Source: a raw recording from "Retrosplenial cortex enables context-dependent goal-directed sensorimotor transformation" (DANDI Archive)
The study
Thirsty head-fixed mice learn to lick for water within 1 s of a 3 ms deflection of one whisker, but only while one of two background noises plays; licking after a tone is always rewarded. The authors ask how context changes cortical activity from sensation to movement.

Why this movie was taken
It is one of many imaging sessions, not chosen for what it shows. Awake mouse, left dorsal cortex through the cleared skull, widefield fluorescence; single cells are not resolved. jRGECO1a (line inferred): brighter means more neuronal population calcium, but blood volume also alters brightness. One dF/F panel, black -2.9% to white +10.0%, relative to each pixel's 25th percentile; no haemodynamic, motion or bleaching correction. Anterior right, lateral up, midline along the bottom; top right corner is outside the brain. 200 frames, 0.15 s each (15 raw frames averaged), 0-29.85 s, lightly smoothed. Brown noise (whisker rewarded). Whisker deflections at 2.9, 11.6, 20.6, 28.9 s; first licks about 3.4, 12.0, 20.9, 29.2 s, each with water. Approximate atlas positions (x from left, y from top, %): whisker S1 (36,42), S2 (34,26), tongue/jaw S1 (61,41), tongue/jaw M1 (74,52), anterolateral motor (80,66), whisker M1/M2 (70,81), retrosplenial (43,90).

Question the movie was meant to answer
Does cortical fluorescence change around whisker deflections and licks, where and when, and is it similar across trials?

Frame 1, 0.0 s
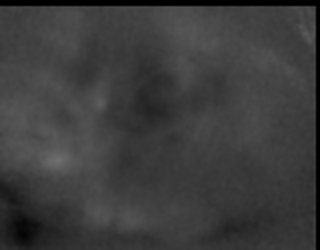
The left dorsal cortex of an awake, thirsty mouse is between trials, with weak, patchy population activity and no whisker deflection until 2.9 s. Each point pools many neurons, probably weighted toward superficial layers and their neuropil: spikes and synaptic input let calcium in, and jRGECO1a brightens over tens of milliseconds and fades over several hundred. From other work, a whisker deflection reaches whisker S1 through brainstem and thalamus and spreads within tens of milliseconds to S2 and whisker motor cortex. If the mouse licks, anterolateral and tongue/jaw motor areas engage, then tongue and jaw sensory feedback returns. Brown noise marks whisker touch as rewarded, so these trials probe how sensation becomes licking; at 0.15 s per frame, the earliest relay steps will merge.

Now most of the cortex sits near its own low baseline. Small foci just behind whisker S1 and in posterior, probably visual or parietal, cortex are about 1-2% above it, while cortex between whisker S1 and tongue/jaw S1 is slightly below. No sensory or motor area stands out as a coordinated response. This unevenness probably reflects spontaneous activity or small movements; blood volume could contribute, particularly to the dark posterior medial corner, since haemodynamics are uncorrected.

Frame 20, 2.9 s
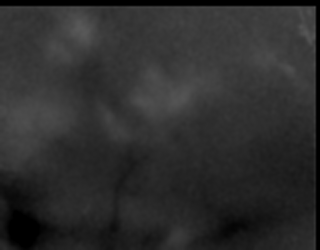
Before the whisker deflection, the cortex is not silent: weak spontaneous activity keeps moving between areas. Limb S1, anteromedial to whisker S1, brightens to nearly 3% at 0.2-0.3 s and to almost 2% again at 2.5 s, each time fading within a few tenths of a second, so small limb or posture movements are plausible. By 0.9 s, posterior cortex, the region around whisker S1 and tongue/jaw S1 are modestly brighter together; by 1.5 s, much of the cortex has dimmed. At 1.7-2.0 s, a small focus at the medial edge of whisker S1 brightens without a deflection, so self-generated whisking or ongoing network activity is a plausible source. Beside it, posterior, probably visual, cortex drops to the display floor at 1.8 and 2.1 s. Such isolated patches also occur in other jRGECO1a mice of this dataset but not in posterior or whisker cortex of two calcium-insensitive recordings, so brief local quiet is likelier than a shadow.

At 2.9 s, the cortex between whisker S1 and tongue/jaw S1, below its baseline at the start, is now about 1% above it, whereas medial and frontal motor areas are low. A faint streak at whisker S1 is no stronger than its earlier fluctuations, so no touch response can be claimed; this frame may only just meet the deflection. The dark branching line medial to whisker S1 is probably a vessel, so blood volume or brain position may contribute to the dimming.

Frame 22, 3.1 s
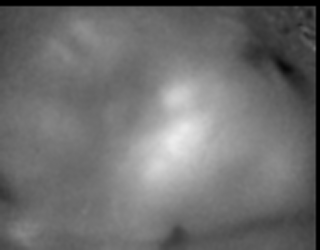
The cortex moves within two frames from a focal touch-like signal to a strong, widespread response, before the first lick near 3.4 s. At 3.0 s, the first frame after the deflection, a patch at whisker S1 rises to about 3.5%, roughly 1% above its surroundings, with a fainter band toward S2. That place and timing fit whisker input arriving through thalamus, although the cortex around it is already rising.

By 3.1 s, whisker S1 holds near 3% but no longer stands out, because other areas have overtaken it. An oblique strip anteromedial to it reaches about 9%, with a separate spot at its lateral end, near tongue/jaw S1. The strip probably covers forelimb and hindlimb S1, so limb or trunk movement triggered by the deflection is the likeliest source; without video this is a guess. Most other cortex rises to about 2-4%, including a modest anterolateral motor patch that could reflect lick preparation.

Blood volume normally changes too slowly to explain this jump. Changes at the brain's anterolateral edge suggest movement there, but a smooth, internal strip points mainly to neuronal calcium.

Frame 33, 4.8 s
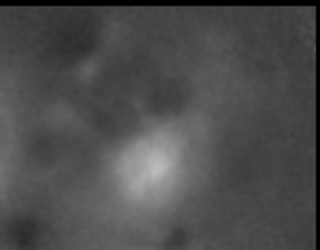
The lick-related network peaks and then switches off, while limb somatosensory cortex outlasts it. By 3.5 s, just after the first lick and its water, anterolateral and tongue/jaw motor cortex reach roughly 5-6% and the spot near tongue/jaw S1 about 7-8%, fitting tongue and jaw motor commands plus returning sensory feedback. That spot was already active before the first lick, so early mouth movement may have contributed. Both fade slowly through 4.5 s, and by 4.8 s they sit near baseline, perhaps as licking stops.

The limb patch is still near 6%, its peak now more posteromedial, probably toward hindlimb or trunk S1. Such persistence exceeds a brief touch response and supports continuing body movement or posture change. Whisker S1 declines from about 3% to 1% between 3.1 and 3.6 s, the pace of a brief response decaying through jRGECO1a, whose signal halves in about 0.4 s in visual cortex (PMC4846379); it shows no sustained activation.

Posterolateral cortex goes dark at 3.8-3.9 s, starting from the field edge. Lost light during the mouse's movement is possible, but a sudden fall in calcium cannot be excluded. Vessel outlines and edge ripples, strongest until 4.2 s, indicate brain movement that could distort small local signals.

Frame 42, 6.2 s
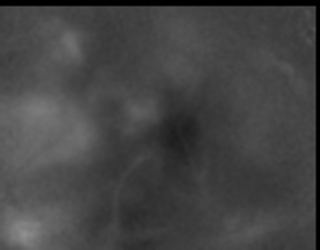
The trial's body-movement response ends, and activity shifts to posterior cortex. Limb S1 falls from about 6% to 3-4% by 5.4 s and to about 1% by 5.7 s, fast enough to suggest that its neurons largely stop firing and jRGECO1a releases its calcium. That would fit the animal settling, though without video this is a guess. A modest rise near tongue/jaw S1 at 5.3-5.4 s may reflect late licking; motor cortex shows no matching surge.

By 6.2 s, the anterior edge of the former limb patch lies about 1-1.5% below baseline. Reduced firing could do this, but blood volume rising after seconds of activity would also absorb light, and the curved vessel-like line nearby supports a vascular or movement contribution.

Cortex posterior to whisker S1, probably visual, starts as a small focus at 5.1 s and becomes a broad patch near 3-4% at 6.0 s. With no deflection here, this is probably spontaneous or arousal-related activity. The posteromedial corner also rises from below baseline to about 4%, but it brightens with the vessel lines, as it does during movement in calcium-insensitive mice, so brain position or blood is its likelier source.

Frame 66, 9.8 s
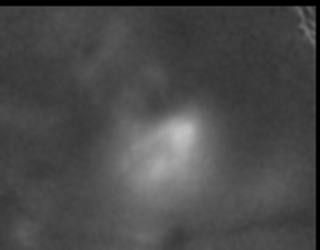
Limb somatosensory cortex becomes strongly active again between trials, without a whisker deflection or reported first lick. By 9.8 s its oblique patch has a peak near 7% at the anterolateral end, probably forelimb S1, and another near 5-6% toward hindlimb S1. The same patch followed the deflection at 3.1 s, so it does not need whisker input; a spontaneous limb or posture movement is the likeliest cause. Brain movement at the anterolateral edge agrees, while motor cortex rises only weakly.

Before that, activity and quiet alternate between sensory areas. Posterior, probably visual, cortex stays raised and surges to about 6% at 8.2-8.4 s, as cortex between whisker S1 and tongue/jaw S1 reaches 5-6%, perhaps with face or forelimb contact; both fade by 8.9 s. Dark patches lie over whisker and limb S1 at 6.3 s, over face cortex at 6.8-7.8 s, along anterolateral cortex at 8.2-8.8 s and over whisker S1 at 9.2 s. They change within a frame or two, yet the cortical patches beside them stay bright. Isolated patches like these recur in other jRGECO1a mice and not over whisker S1 in calcium-insensitive ones, so brief local falls in activity are likelier than passing shadows; this clip cannot show what quietens the neurons.

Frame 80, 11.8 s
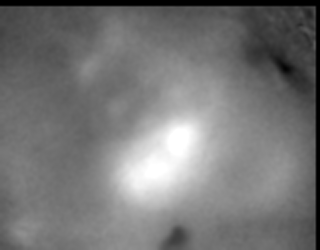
The second whisker trial recruits the same widespread network as the first, again before the first lick (12.0 s), but limb S1 switches on before touch. It rises to 5% at 10.5-10.7 s, falls to about 1-2% by 11.1 s, then reaches about 5.5% at 11.4 s, in a frame that ends before the 11.6 s deflection, and about 7% by 11.6 s. A spontaneous limb or posture movement was therefore already under way. By 11.8 s its forelimb and hindlimb/trunk peaks are at or above the 10% display limit, so the trial adds to that movement, perhaps through a startle or the start of licking.

The rest of the cortex rises to about 3-5%, including an anterolateral motor patch near 4-5%, consistent with lick preparation. At 11.7 s, the first frame after touch, a compact spot about 1% above its surroundings appears at whisker S1, where one appeared at 3.0 s; that repeat supports a small touch response. The streak behind S2 predates the deflection. The sharp dark streak at the anterolateral edge indicates brain movement.

Posterior cortex, probably including visual cortex, falls to the display floor at 10.1 s and has largely recovered one frame later, while limb S1 dips too. Similar visual-cortex patches in other jRGECO1a mice favour a brief fall in activity over a shadow.

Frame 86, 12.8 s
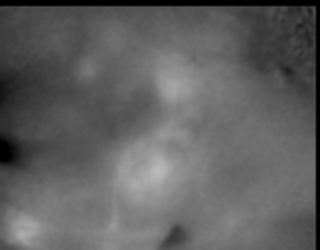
The licking network peaks with the first lick and subsides at about the same pace as in the first trial. At 12.0-12.2 s, anterolateral and tongue/jaw motor cortex reach roughly 5-6%, fitting tongue and jaw commands around the lick and its water, then fall to about 3-4% by 12.6 s and 2.5-3% by 12.8 s. A focus near tongue/jaw S1 becomes distinct and remains near 5% at 12.8 s, probably reflecting continued oral sensory feedback.

Limb S1 is saturated at 12.0 s, then its forelimb end falls to about 6% by 12.4 s and below 5% by 12.6 s, leaving the more posteromedial hindlimb/trunk part near 6-7%. The first trial showed the same shift, so the limbs' movement may end before postural input does. Whisker S1 shows only a faint, intermittent spot, not a sustained response.

The posteromedial corner rises to about 5-6%, but it flickers with a nearby vessel outline, so brain movement probably dominates there. Darkness at the posterior edge advances and retreats abruptly while the mouse licks. Lost light during movement could cause this, but speed alone does not rule out a fall in calcium.

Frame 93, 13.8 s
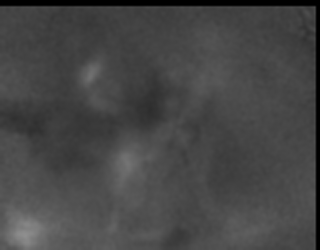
The second trial's response ends in the same order as the first: oral sensory cortex switches off before body cortex. The focus near tongue/jaw S1 holds at about 5-6% to 12.9 s and falls below 2% by 13.2 s, probably as licking and its feedback stop. Frontal motor cortex also settles near baseline. Meanwhile hindlimb/trunk S1 climbs to about 7% at 13.2 s, suggesting another body adjustment, then drops to about 3% by 13.8 s. That fall is fast enough for firing to have largely stopped while jRGECO1a loses calcium. The last focus lies at its posterior edge, perhaps trunk S1.

A small streak behind S2 sharpens to about 3-4% at 13.5 s and outlasts the licking focus; spontaneous whisking or auditory input is possible. The posteromedial corner's signal disappears at 13.2 s and has returned by 13.7 s. The medial vessel line fades with it, strengthening the case for brain movement. The posterior darkness at 12.9-13.1 s clears within one frame, just as the licking focus switches off. That timing ties it to the licking bout, whether by lost light during movement or by suppressed posterior activity.

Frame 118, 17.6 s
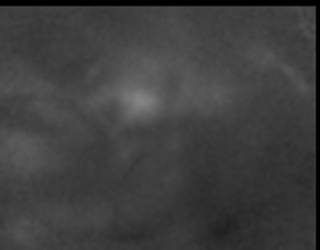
The cortex returns to spontaneous activity between trials, with brief face-area foci and one limb surge. Limb S1 is about 1.5% below baseline at 14.4 s, repeating the dip after the first trial; reduced firing or delayed blood-volume changes could explain it. By 15.0 s the dip has gone. At 17.1 s limb S1 jumps within one frame to about 5% at its forelimb end and 4% toward hindlimb/trunk S1, then fades to below 1% by 17.6 s. No deflection or first lick falls here, so a brief limb or posture movement is plausible.

Posterior and posterolateral cortex, probably visual and auditory, brightens at 15.0 s, dims by 15.6 s and partly recovers by 16.4 s, so this is fluctuation rather than one sustained state. The posteromedial corner's signal fades gradually and is absent at 17.0 s.

At 16.0-16.8 s, foci of about 3% appear at the anterior edge of whisker S1 and near tongue/jaw S1. They weaken, then the former returns at nearly 4% by 17.6 s, with a faint extension toward tongue/jaw S1. No deflection occurs here, so snout contact or whisking is plausible. Whisker and frontal motor cortex rise no more than about 1%, giving no sign of a coordinated licking response.

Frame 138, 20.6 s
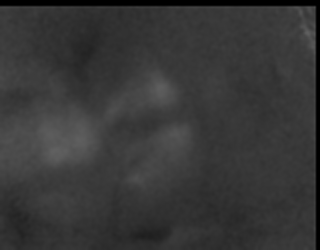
Before the third deflection, the cortex stays in spontaneous activity that hops between sensory areas without recruiting the licking network. The face-area focus fades by 18.0 s as a brief posterolateral focus, probably auditory cortex, reaches about 3-4%. Limb S1 then surges again: it jumps to over 4% at 18.2 s and about 6% at 18.3 s, close to its 9.8 s peak, before fading to about 1.5% by 18.6 s, with a weaker echo near 2% at 18.9 s. With no deflection or first lick, a brief limb or posture movement is the likeliest source, and frontal motor cortex rises only about 1%. By 19.5 s an oblique band at the anterior edge of whisker S1 reaches nearly 4%, then largely disappears by 20.1 s, fitting self-generated whisking or snout contact.

Cortex behind whisker S1, probably visual or parietal, is more persistent: active from 18.2 s and still near 2% now. Arousal could sustain it, though blood volume may contribute.

At 20.6 s, limb S1 is only about 1-2% above baseline and frontal motor cortex is near baseline. A weak arc reaches whisker S1, but the 19.5 s band was stronger without touch, so it is not clearly a whisker response. This quieter start gives the coming response a cleaner baseline than the second trial's.

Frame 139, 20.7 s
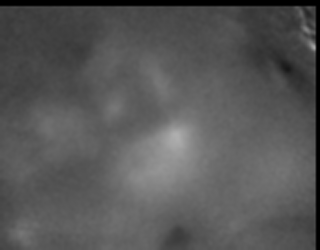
The third deflection sets off the same fast, widespread response as the first two, again before the first lick (20.9 s). In one frame most cortex rises from near baseline to about 2%, and limb S1 from 1-2% to about 6% at its forelimb end and 4% toward hindlimb/trunk. Because limb S1 started quiet, this rise is more convincingly tied to touch than in the second trial; a reflexive startle or posture change remains the likeliest, unproven, cause.

A compact spot now sits at whisker S1, about 1% above its surroundings. Similar spots in the earlier trials make a touch response more credible, though still weak, and it overlaps the end of the arc at 20.6 s. Anterolateral and tongue/jaw motor cortex form a broad, shallow rise near 2.5-3%, consistent with early lick preparation.

Posterior cortex gains little, so its earlier activity was probably separate. The dark streak at the anterolateral edge again indicates brain movement, which may add to small local changes.

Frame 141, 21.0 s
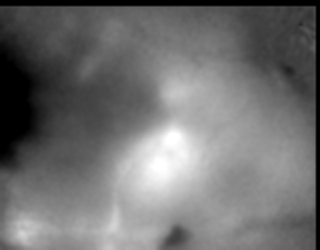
The licking network reaches full strength around the first lick (20.9 s) and its water, as in both earlier trials. Anterolateral and tongue/jaw motor cortex climb from about 3% to 5% by 21.0 s, fitting tongue and jaw commands. A focus near tongue/jaw S1 appears by 20.9 s at about 5-6% and persists, probably reflecting oral contact and sensory feedback.

Limb S1 rises faster and higher: its forelimb and hindlimb/trunk parts merge near 8-9% at 20.9 s, and both peaks reach the display limit by 21.0 s. This third repeat supports body movement accompanying licking.

The spot at whisker S1 has lost its contrast by 20.9 s, partly because its surroundings brighten. Whisker S1 itself fades more gradually, from nearly 3% at 20.7 s to about 2% and then 1.4%, which fits a brief touch response decaying through jRGECO1a (signal half-decay about 0.4 s in visual cortex, PMC4846379). A new streak behind S2 may be auditory.

Posterior cortex darkens abruptly from its edge within one frame, as it did around the earlier licks. Lost light during movement or a fall in posterior calcium could cause this, and it may also dim whisker S1. The posteromedial corner brightens alongside the vessel line, so brain movement probably contributes.

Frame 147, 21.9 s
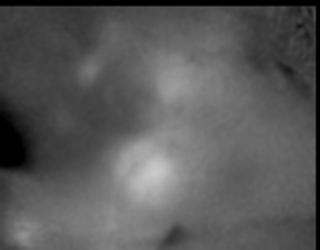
The third response starts to subside, with motor and forelimb cortex declining before hindlimb/trunk cortex, as in the earlier trials. Limb S1 stays near the 10% display limit at its peaks through 21.5 s, then its forelimb end drops to about 3-4% by 21.9 s, leaving a hindlimb/trunk peak near 7%. This sequence also followed the second deflection, but begins later relative to touch here. Such variable timing fits body movement better than a fixed touch response; probably the forelimbs quieten for now while postural input continues.

Frontal motor cortex falls from about 4-5% to 2-3%, consistent with waning lick drive. The focus near tongue/jaw S1 stays above its surroundings but fades to about 4-5%, perhaps as oral feedback weakens. Whisker S1 shows no sustained response.

The streak behind S2 condenses into a spot near 3%, where one appeared late in trial two; auditory or whisking-related input is possible. Posterior darkness spreads furthest at 21.2-21.3 s and has shrunk to the edge by 21.8 s; lost light or suppressed visual activity remain possible. The posteromedial corner dims at 21.8 s and recovers within a frame, favouring brain movement over firing.

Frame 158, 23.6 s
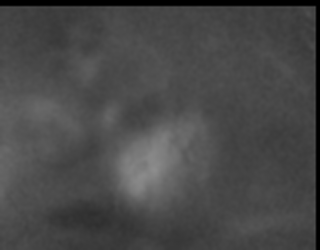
The licking network switches off while limb S1 surges once more before it too declines. The focus near tongue/jaw S1 fades markedly by 22.2 s and is almost gone by 22.5 s; frontal motor cortex settles near baseline by 22.8 s, fitting the end of licking and its oral feedback.

Limb S1 instead spreads back toward its forelimb end from 22.1 s, reaching almost 9% there at 22.6 s. A second body adjustment, with the limbs moving again after licking, is plausible, and it separates limb S1 activity from licking. The patch then falls from about 7% at 23.3 s to 4% by 23.6 s, fast enough for firing to have largely dropped while jRGECO1a loses calcium.

The spot behind S2 outlasts the licking focus before fading, as in trial two. Cortex behind whisker S1, probably visual, rises to about 2%, and a faint focus at whisker S1 appears without touch. Brightness in the posteromedial corner flickers with the vessel line, again favouring brain movement.

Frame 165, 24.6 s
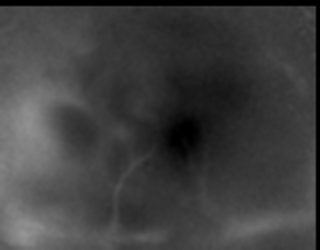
Limb S1 finishes its long activation and falls below its own baseline, the deepest dip so far. Its decline pauses first: the hindlimb/trunk part holds near 5% until 23.9 s, then drops to about 2% in one frame, fitting the end of body movement. The forelimb end keeps darkening to near the -2.9% display limit by 24.6 s, and the dimming spreads toward tongue/jaw S1 and anterolateral cortex. Limb S1 also dipped after both earlier trials, to about -1.5%. The dip is fast and confined to one area, which points to reduced firing after the movement; blood volume, which typically peaks a second or more after activity and absorbs light, may add to it, and the signal cannot separate them.

A small focus between whisker S1 and tongue/jaw S1 reaches about 3% at 24.0-24.3 s, perhaps from snout contact, then fades. Posterior, probably visual, cortex instead climbs to about 4%, as after the first trial, suggesting a recurrent post-movement state, perhaps arousal-related. The posteromedial corner brightens together with the vessel line, again favouring brain movement.

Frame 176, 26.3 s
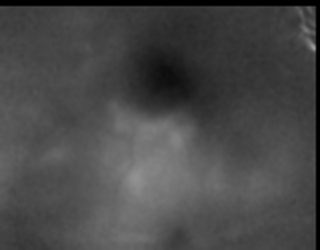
Limb S1 switches on again between trials, while the raised posterior activity subsides. By 26.3 s the limb patch reaches about 3-4%, with foci of 4-5% near forelimb and hindlimb/trunk S1, after its forelimb end sat near the display floor at 25.9 s. As no deflection or first lick falls here, a spontaneous posture or limb movement is plausible; ripples at the brain's anterolateral edge agree. Motor cortex near the whisker and tongue/jaw areas rises only to about 2%.

Posterior, probably visual, cortex holds a focus near 5% through 25.9 s, then fades to about 1-2%. A brief focus beside whisker S1 at 25.6-25.8 s could reflect self-generated whisking or snout contact.

Face and anterolateral cortex darkens to the display floor from 24.9 s, and forelimb S1 clears and re-darkens between 25.5 and 25.9 s, too fast for blood volume alone. The patch covers face and neighbouring motor cortex while its rim and posterior cortex stay bright, and two other jRGECO1a mice show a similar patch. The two calcium-insensitive mice darken frontally only as a sheet from the anterolateral edge. A brief collective fall in orofacial sensorimotor activity is therefore likelier than a passing shadow, though what causes it is unknown.

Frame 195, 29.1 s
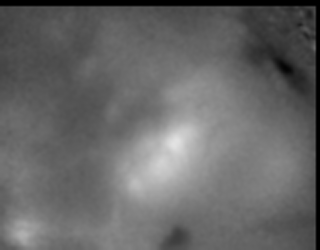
Limb S1 and the licking network respond to a fourth deflection (28.9 s) as they did to the other three, this time from the quietest start. Limb S1 lost its spontaneous activity by 26.7 s and, apart from a brief rise to about 2% at 27.3 s, stayed near baseline through 28.7 s. By 29.1 s, around the first lick, its forelimb end is near 9% and its hindlimb/trunk end near 6%. That strengthens the link with the trial; a startle, posture change or movement accompanying the lick remains the likeliest, unproven, source.

Tongue/jaw S1 and anterolateral motor cortex rise broadly to about 4%, fitting lick commands; only tongue/jaw S1 had begun a shallow rise before touch. In the first frame after touch, a whisker S1 spot about 1% above its surroundings recurs at the place seen in the other trials, so a small touch response is now well supported. Between whisker and tongue/jaw S1, a focus at 28.2-28.7 s precedes touch, so self-generated whisking or snout contact is plausible.

The dark patch over face cortex returns at 27.2 s, then disappears as posterior, probably visual, cortex darkens from 27.6 s and recovers by 28.9 s. This posterior patch resembles ones in two other jRGECO1a mice, favouring local quiet that moves between areas over a shadow. Brightening of the posteromedial corner accompanies edge movement again.

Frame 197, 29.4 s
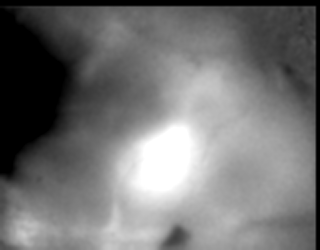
The licking and body-movement networks reach full strength just after the first lick (about 29.2 s) and its water, as in the other three trials. Limb S1 grows from separate foci into one patch: its forelimb end nears the 10% display limit by 29.3 s, and most of the patch exceeds it by 29.4 s, fitting vigorous limb or trunk movement. Tongue/jaw S1 climbs from about 4% to 6-7% and anterolateral and tongue/jaw motor cortex to about 5-6%, probably combining tongue and jaw commands with oral feedback. In a calcium-insensitive mouse these areas darken around licks, so movement or blood would not produce such a rise. Medial frontal cortex, including whisker M1/M2, also rises to about 4-5%, but there part of the rise may be movement, which brightens medial cortex in that control.

The whisker S1 spot loses its contrast by 29.3 s, as the cortex around it rises; whisker S1 itself only slips from about 2.6% to 1.9%. The streak behind S2 returns and could be auditory.

Posterior cortex blacks out from its edge within one frame, as after the earlier first licks. Lost light during movement or suppressed posterior activity could explain it; the signal alone cannot separate them. The posteromedial corner brightens with the vessel line, again suggesting brain movement.

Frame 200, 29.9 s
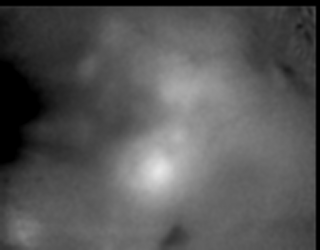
The licking network begins to subside about half a second after the fourth first lick, while body and oral sensory cortex stay active. Anterolateral and tongue/jaw motor cortex fall from about 5-6% at 29.4 s to 2.5-3.5%, fitting waning lick drive. A focus near tongue/jaw S1 persists at about 5%, its anterior part fading first, perhaps as oral feedback continues.

Limb S1 splits again into two peaks by 29.6 s. Its forelimb end drops from saturation to about 5-6% by 29.9 s, while hindlimb/trunk S1 peaks near 8-9%. That early forelimb decline recurs in every trial, though the forelimb revival in trial three shows that it need not be final, and this recording stops too soon to tell.

Whisker S1 shows no sustained response, while the spot behind S2 reappears. Across four trials, a small, brief whisker S1 spot followed each touch within one frame and was soon dwarfed by the limb and licking activity. All four trials were rewarded licks, so touch, movement and reward cannot be separated within this clip. In another session from this mouse, a deflection without a lick gave the whisker spot but almost no limb or motor rise, whereas a rewarded tone gave the limb and motor rise without the spot; that favours movement or reward as the source of the large response.

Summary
Whisker touch should reach whisker S1 through brainstem and thalamus, then spread to S2 and motor cortex; licking engages tongue/jaw and anterolateral motor cortex, and movement returns sensory feedback. Here each deflection (2.9, 11.6, 20.6, 28.9 s) was followed in the next frame by a small whisker S1 spot, about 1% above its surroundings, and within two frames by a broad calcium rise of about 2-5%, before or around the first lick. Limb S1 rose most, to about 9% or beyond the 10% display limit, while frontal motor cortex and tongue/jaw S1 peaked around the licks (3.5, 12.0-12.2, 21.0, 29.4 s). In the three trials seen to their end, the licking network switched off first and limb S1 outlasted it, until about 5.7, 13.8 and 24.3 s; the fourth was still active at 29.9 s. Between trials, activity moved among face, posterior and limb areas. Limb S1 surged without touch to about 3-7% (0.3, 9.8, 10.7, 17.1, 18.3 and 26.3 s), and face or visual cortex repeatedly fell briefly below baseline.

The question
Yes for change, timing and broad similarity. Fluorescence rises after all four deflections: a brief spot at whisker S1 (3.0, 11.7, 20.7, 29.0 s), a dominant limb S1 rise, then about 5-6% in tongue/jaw and anterolateral motor cortex around the licks. The whisker spot recurs at one place in the first frame after every touch, so a small touch response is well supported, although similar foci sometimes occur without touch. It fades over a few tenths of a second, as expected for jRGECO1a (half-decay about 0.4 s in visual cortex, PMC4846379), and is soon overtaken by its surroundings. Focal whisker S1 and S2 responses are known from wide-field imaging of a related task, where broader activation was largely ascribed to preparatory movement (PMC8285666). Limb S1's duration varies, and in trial two it rose before touch (11.4 s). At 0.15 s per frame, the order of early relays is lost. Because every deflection led to a rewarded lick, touch, movement and reward cannot be separated in this clip, and context cannot be tested. Blood volume and brain movement remain uncorrected; in calcium-insensitive mice they brighten the posteromedial corner and medial vessels, but do not reproduce the limb S1 or lick-motor rise. The posterior darkness around licks is unexplained.

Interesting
1. Limb S1 dominates a whisker-licking task and also activates without touch (9.8, 17.1, 18.3, 26.3 s). It may report uninstructed limb or posture movement. In another session from this mouse, it rose with a rewarded tone but hardly at all with a deflection that drew no lick, while the whisker spot did the opposite. The activation is clear, its cause only likely. Paw and body video, with regression on movement across many unlicked deflections, would test this.

2. Forelimb S1 declined before hindlimb/trunk S1 in all four trials (12.6, 21.9 and 29.9 s show it best), but revived at 22.1-22.8 s. Forelimb movement may stop while postural input continues. I am moderately sure of the pattern, less of the cause. Limb tracking and somatotopic mapping by touching each limb could test it.

3. Between trials, visual cortex (1.8, 10.1, 28.1 s) and orofacial cortex (24.9-26.4, 27.2 s) fell to the display floor as separate patches within a frame or two. Similar patches appear in two other jRGECO1a mice; in two calcium-insensitive mice visual cortex stays free of them and frontal darkening spreads from the edge. Local falls in neuronal activity are therefore likelier than shadows. Confidence is moderate, since only two controls were seen and their movements may differ. Simultaneous electrode recording and reflectance imaging, with pupil and face video, could test it.

